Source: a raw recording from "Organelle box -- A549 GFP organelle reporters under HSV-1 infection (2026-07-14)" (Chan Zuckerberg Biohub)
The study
Live human A549 lung adenocarcinoma cells, each well carrying one GFP organelle marker, are left uninfected or infected with mCherry-tagged herpes simplex virus 1 (MOI 3) and filmed on a spinning-disk confocal.

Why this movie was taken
It is one of 18 uninfected control fields for this marker (wells A3, B3), to compare with 32 infected fields (C3, D3). This one is well B3. Top left: GFP, labelled ATG101 (autophagosome formation sites); the name is doubtful, as the pattern matches EDC4 (P-bodies) on other plates, so two lines may have been swapped. Top right: label-free phase, one plane. Bottom left: viral mCherry, one plane; no virus was added here. Bottom right: Hoechst (DNA), one plane. Seven frames, 3 h apart, 0 to 18 h after virus went into the infected wells; 0.351 µm per pixel. GFP is a maximum projection that may miss part of the cell depth. Fluorescence has fixed contrast and gamma 0.7; bright parts can saturate. Bleaching, drift and focus are uncorrected. Cells can move, divide or detach unseen between frames.

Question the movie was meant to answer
Without virus, how do the GFP pattern, cell shape, cell number and nuclei look over 18 h, and does anything change?

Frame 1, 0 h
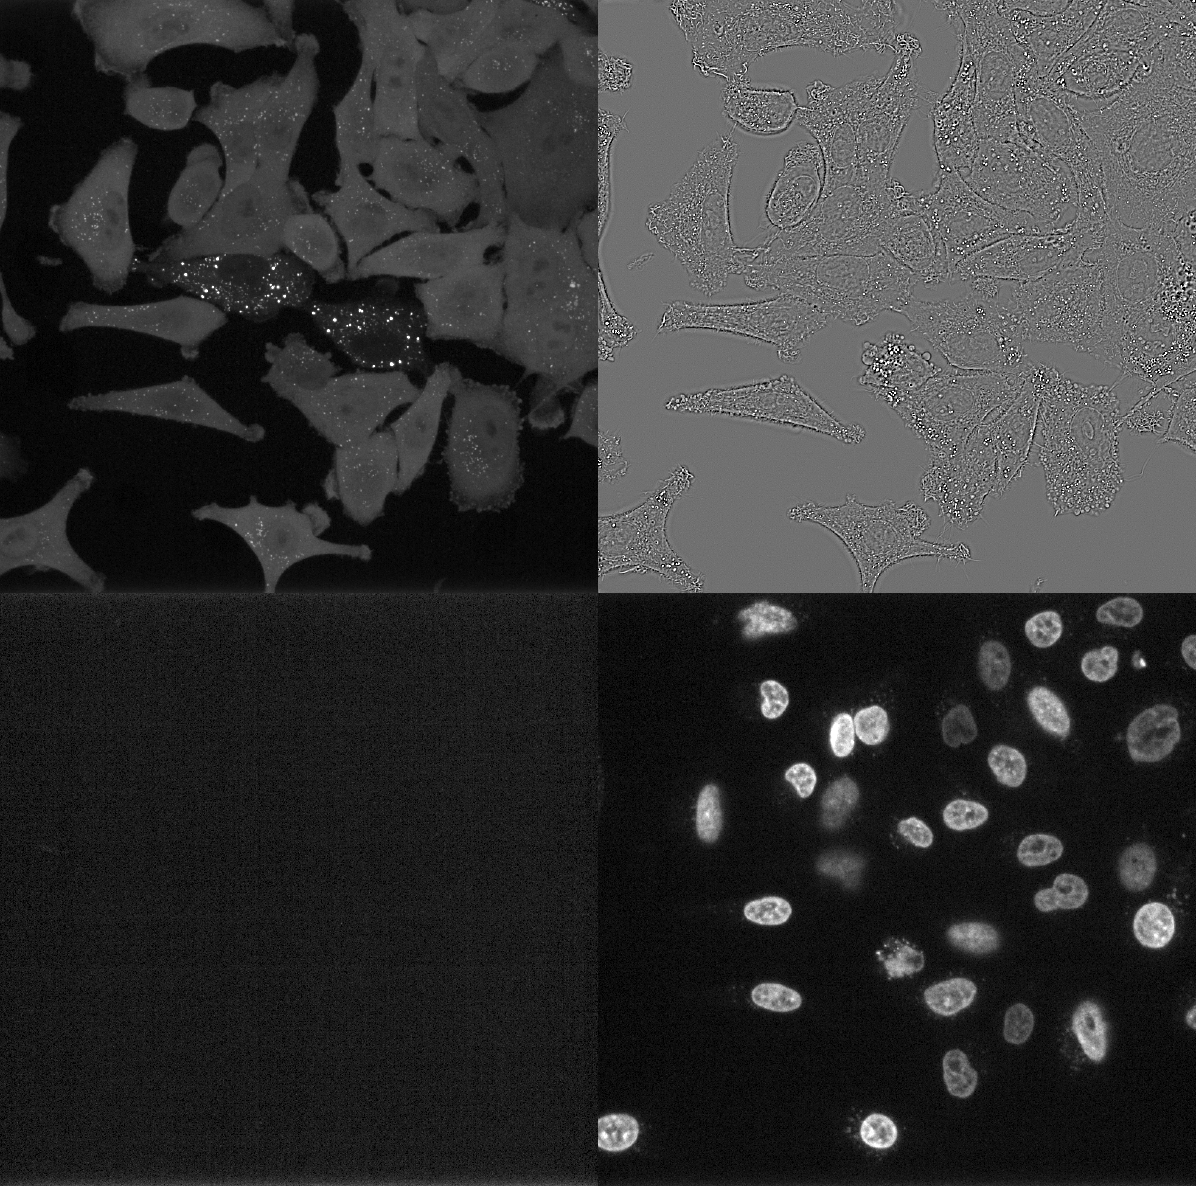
These A549 cells are a spreading, motile epithelial line, growing here as a patchy, sub-confluent layer with flat, spindle-shaped and multipolar cells reaching into open gaps. The labelled protein's identity is uncertain. ATG101 belongs to the ULK1 complex, which starts autophagosomes and gathers into puncta when autophagy is induced, whereas EDC4 scaffolds the mRNA-decapping machinery in P-bodies. Either could give dots over a cytosolic pool, so position alone cannot decide. This uninfected well sets the baseline against which HSV-1 effects on puncta, rounding, nuclei and cell loss will be judged.

At 0 h cells cover a little under 60% of the field, and most hold the marker diffusely with small puncta. Two neighbours differ sharply, with many large, bright puncta in a dim cytoplasm, and similar bright dots belong to a third cell at the upper-right border; these cells may have condensed more of the protein, or may express it differently. Such variation therefore exists without virus. The mCherry panel shows no cell-associated signal, as expected.

Just over 30 nuclei are mostly smooth, oval or indented interphase nuclei with textured chromatin, and I see no clear mitotic figure. One vacuolated cell at a cluster's edge has bright Hoechst-positive specks beside a coherent nucleus. Fainter specks lie beside several healthy nuclei too, so they may be cytoplasmic rather than a sign of death. The nuclei of the two bright-punctate cells look blurred, probably because they lie outside the single Hoechst plane.

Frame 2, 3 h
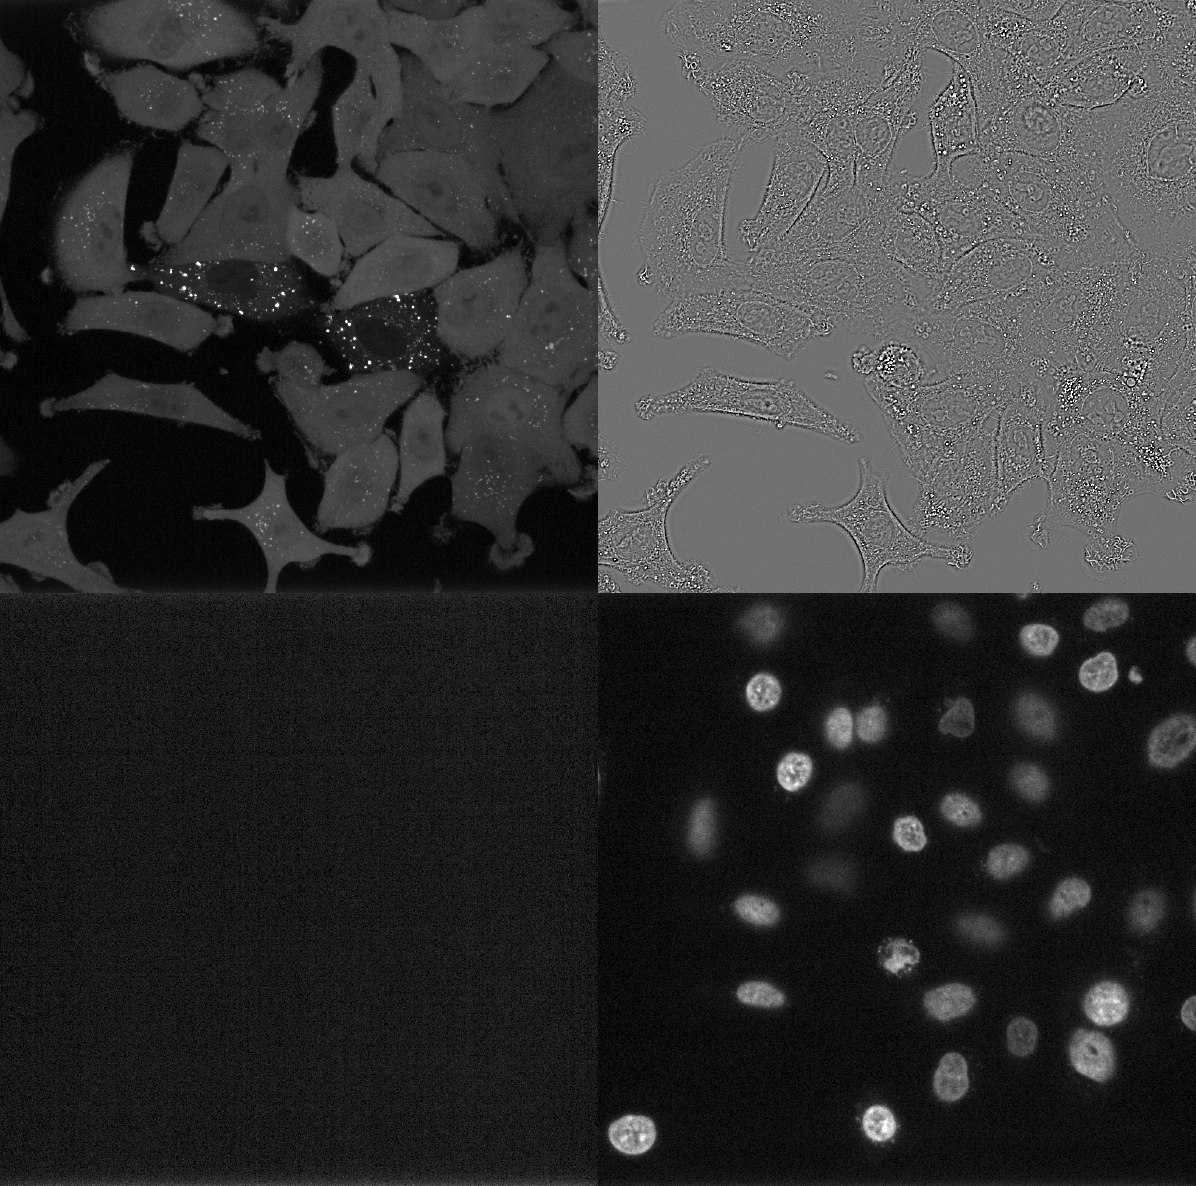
Over these three hours the uninfected cells mainly spread and crawl, and the layer stays healthy. Two compact cells near the upper-left gap flatten out, and their indented nuclei become larger and rounder, probably because spreading changes the forces on the nucleus. On the right, a round-nucleus cell has apparently moved roughly 30 µm to sit beside the formerly spiky-edged cell, which has lost its spiky edge and now sends a narrow process ending in a ruffled fan into the open space, probably an exploratory protrusion. Cell number is about the same, and I see no mitotic figure or clear loss.

The two strongly punctate cells keep their large puncta around dark nuclei, whereas nuclei elsewhere are about as bright as the cytoplasm. The difference is thus stable over 3 h and looks cell-specific, which fits either differing expression or more complete condensation. Other cells show no gain in puncta and, if anything, slightly fewer.

The vacuolated cell is still attached, with specks around an irregular nucleus, so it has not been rapidly lost. Other nuclei look dimmer and blurrier, most simply from focus. mCherry remains blank.

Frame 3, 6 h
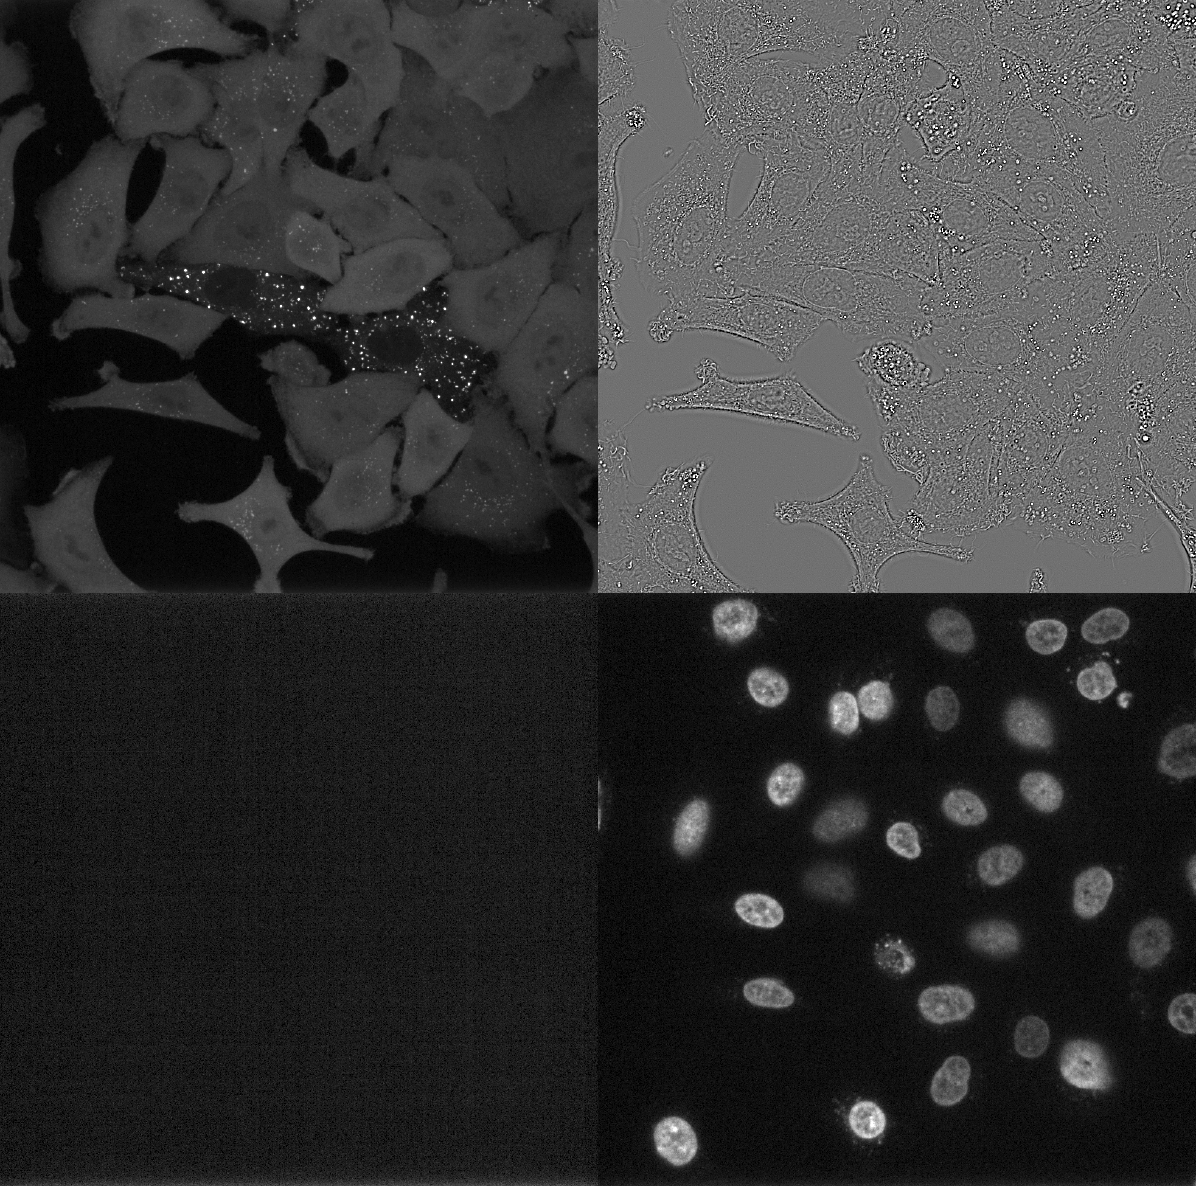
The uninfected cells keep spreading and closing gaps, as motile epithelial cells do when they have free edge; they now cover just over 70% of the field. The granular cell beside the upper gap broadens and nearly fills it while its irregular nucleus becomes a smooth oval, again suggesting that spreading relieves nuclear deformation. The lower-left cell crawls about 15 µm. Many nuclei are sharp again, supporting focus as the cause of the earlier blur, and none looks mitotic. One round nucleus from the right-hand pair is no longer where it was; a long, thin process now runs from that region to the lower-right border like a trailing tail, so its cell probably migrated out of view.

Ordinary cells now hold about half as many detectable puncta as at 0 h. Both strongly punctate cells keep theirs, so bleaching or blur alone does not explain the loss. Probably a stress response to plating or handling is fading; a change in projected depth is possible. The two strongly punctate cells extend and now touch, their puncta spread through a larger area around dark nuclei.

The vacuolated cell is more compact, and its Hoechst signal combines a crescent-shaped nucleus with specks. It retains GFP, so the specks may lie in its granular cytoplasm, and death is not shown. One upper-right nucleus keeps its satellite body and shows more specks, perhaps a micronucleus or engulfed DNA. mCherry stays blank.

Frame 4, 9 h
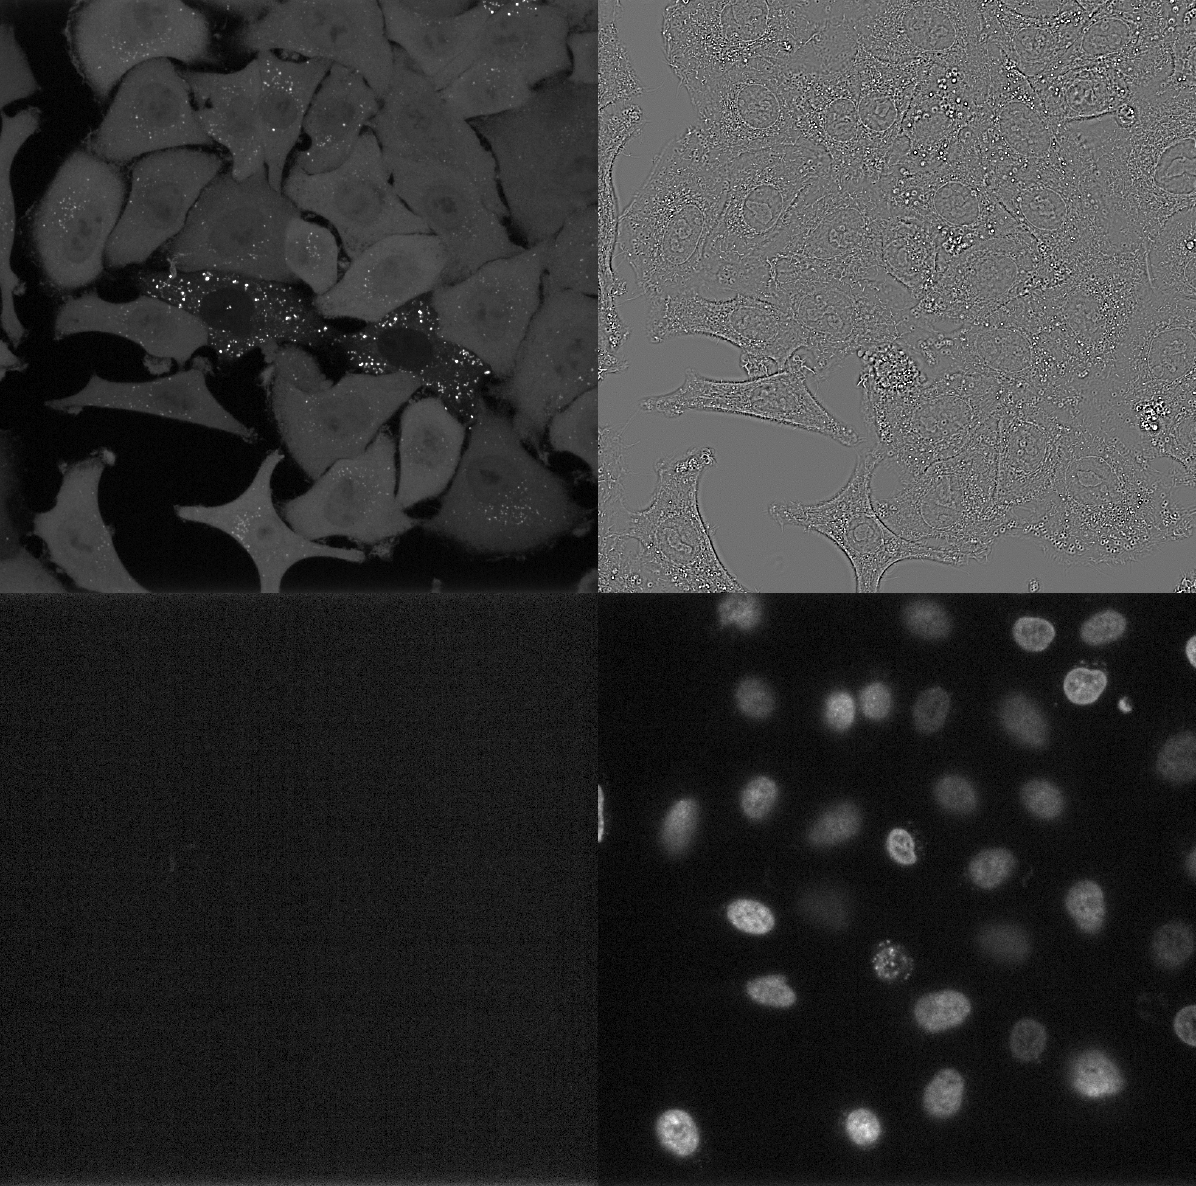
The uninfected layer keeps sealing itself: cells flanking the oval gap on the left spread until they meet, and the refractile cell in the upper middle flattens into its neighbours, probably through continued protrusion and new cell-cell contact. Cells along the lower-left free edge still change shape, one extending an upper process. The number of nuclei is about the same, with no mitotic figure or clear loss.

The two strongly punctate cells keep large puncta and dark nuclei, so this state now spans 9 h. The bright puncta at the upper-right border, visible since 0 h, reach farther into view as that cell shifts. Other cells do not convert; their puncta recover only slightly and stay below the 0 h level.

The vacuolated cell remains attached, its Hoechst signal now a rounder cluster of specks. Its dim, oval GFP outline can still be told from the neighbour it overlaps. A single Hoechst plane through granular cytoplasm could look like this, as could nuclear fragmentation, so its fate is open. The small central nucleus looks more indented, with specks beside it. Many other nuclei blur, probably from focus. A faint mCherry streak lies near the tip of one punctate cell and matches a fibre in the GFP panel, probably autofluorescent debris.

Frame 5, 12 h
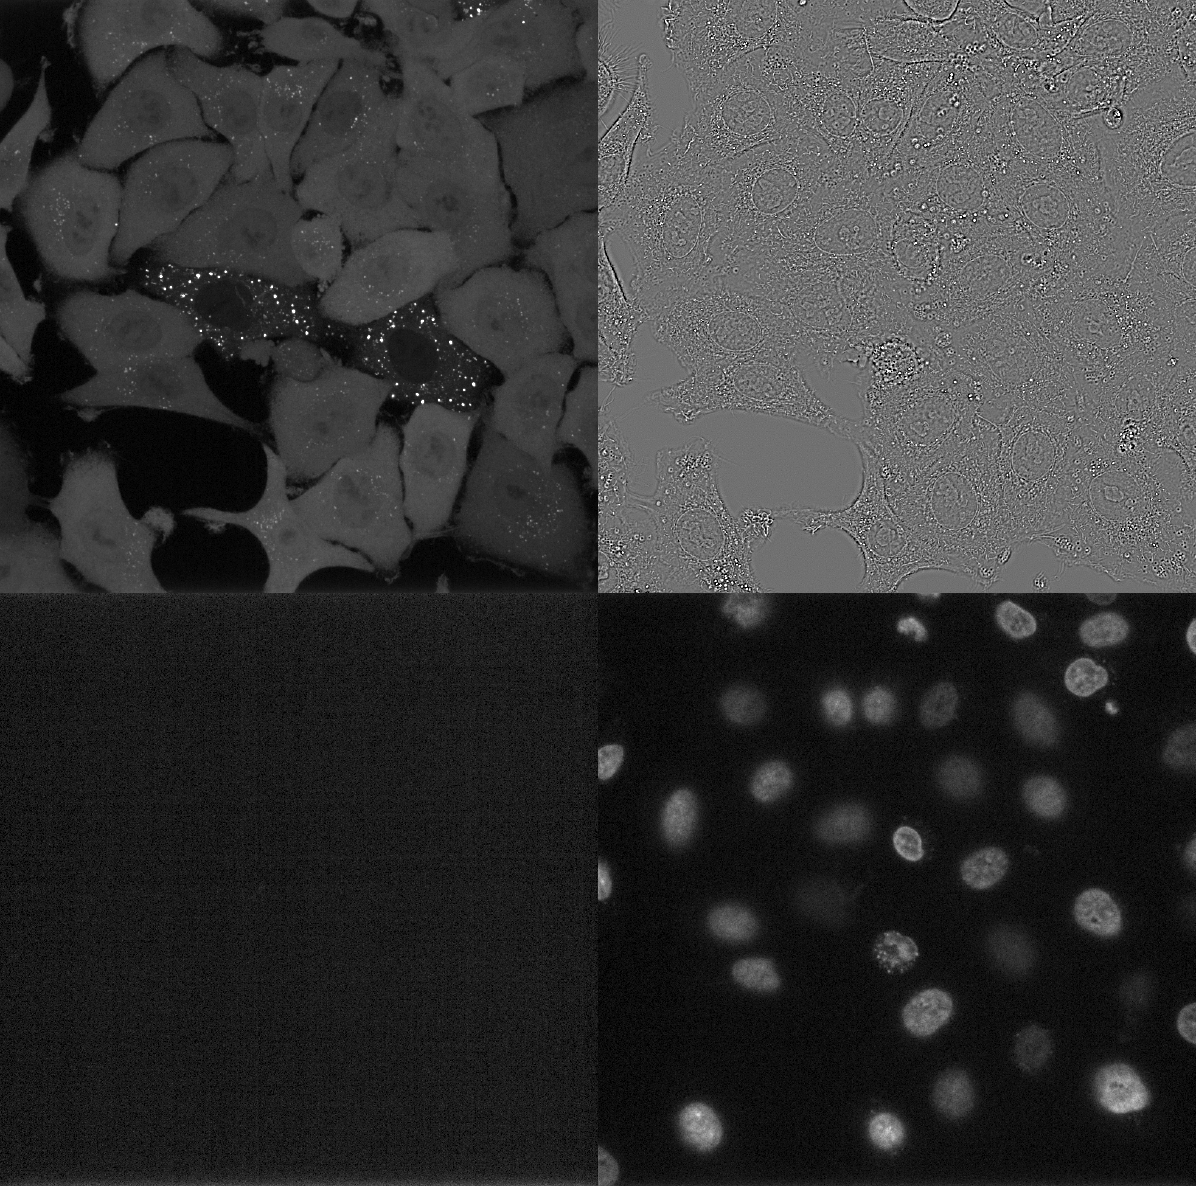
The first division of the movie has probably just finished. Near the top, where one large, blurred oval nucleus lay at 9 h, a narrow cell holds a bright, lobed nucleus about half that size, and a rounded, refractile cell with its own bright nucleus abuts it at the border. Dark gaps with retraction remnants have opened around the pair, as when a mother rounds up and her daughters have not yet respread. The second nucleus is cut by the border and the mitosis fell between frames, so migration into view remains possible.

Elsewhere the uninfected cells keep crawling into free space and making contacts, and now cover about 80% of the field. The spindle-shaped cell at the lower-left gap broadens against the cell above it, while the cell below reaches a multipolar neighbour, splitting that gap in two. Nuclei appear at the left edge, so cells probably migrated in. At the right, a cell seems to have moved next to the second punctate cell.

Both strongly punctate cells keep their puncta and dark nuclei, now for 12 h, and other cells do not convert. The vacuolated cell shows a dim, rounded GFP outline and a curved nucleus with specks beside it. The small central nucleus is a little smoother, so its indentation was at least partly reversible. mCherry shows no cell-associated signal.

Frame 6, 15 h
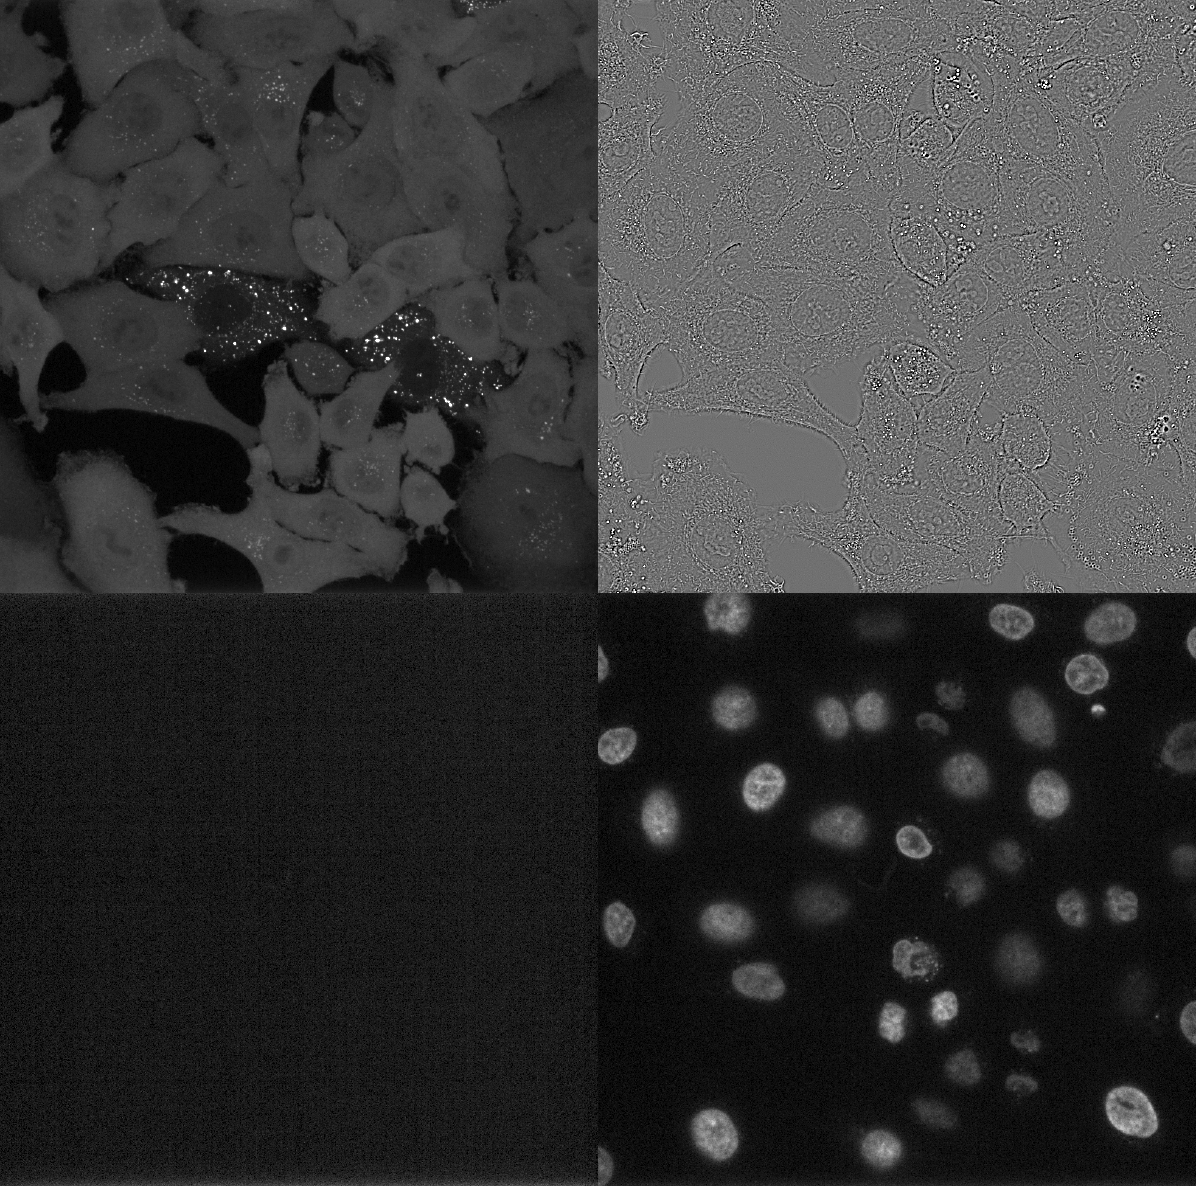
The uninfected layer has entered a burst of division. At six places where one interphase nucleus lay at 12 h, two smaller nuclei now sit side by side, and GFP shows matching pairs of small cells. Four pairs surround the second punctate cell, one lies farther right and one toward the upper gap. Mitosis in such cells usually takes about an hour, so mitotic figures could fall between frames. The daughters' compact, irregular nuclei fit early G1, before full respreading. Six divisions in 3 h, after only one probable division in the first 12 h, suggest partial synchrony, perhaps from plating, though chance is possible. Spreading and migration have meanwhile carried coverage to nearly 90% of the field.

The daughters inherit mostly diffuse marker with few puncta, like their mothers. Both strongly punctate cells remain undivided, with puncta and dark nuclei, now for 15 h.

The vacuolated cell shows a coherent, indented nucleus beside its specks and a smooth, clear GFP outline, so it is alive enough to keep both; the specks are probably cytoplasmic. mCherry shows only a faint streak matching a Hoechst-positive fibre, probably debris.

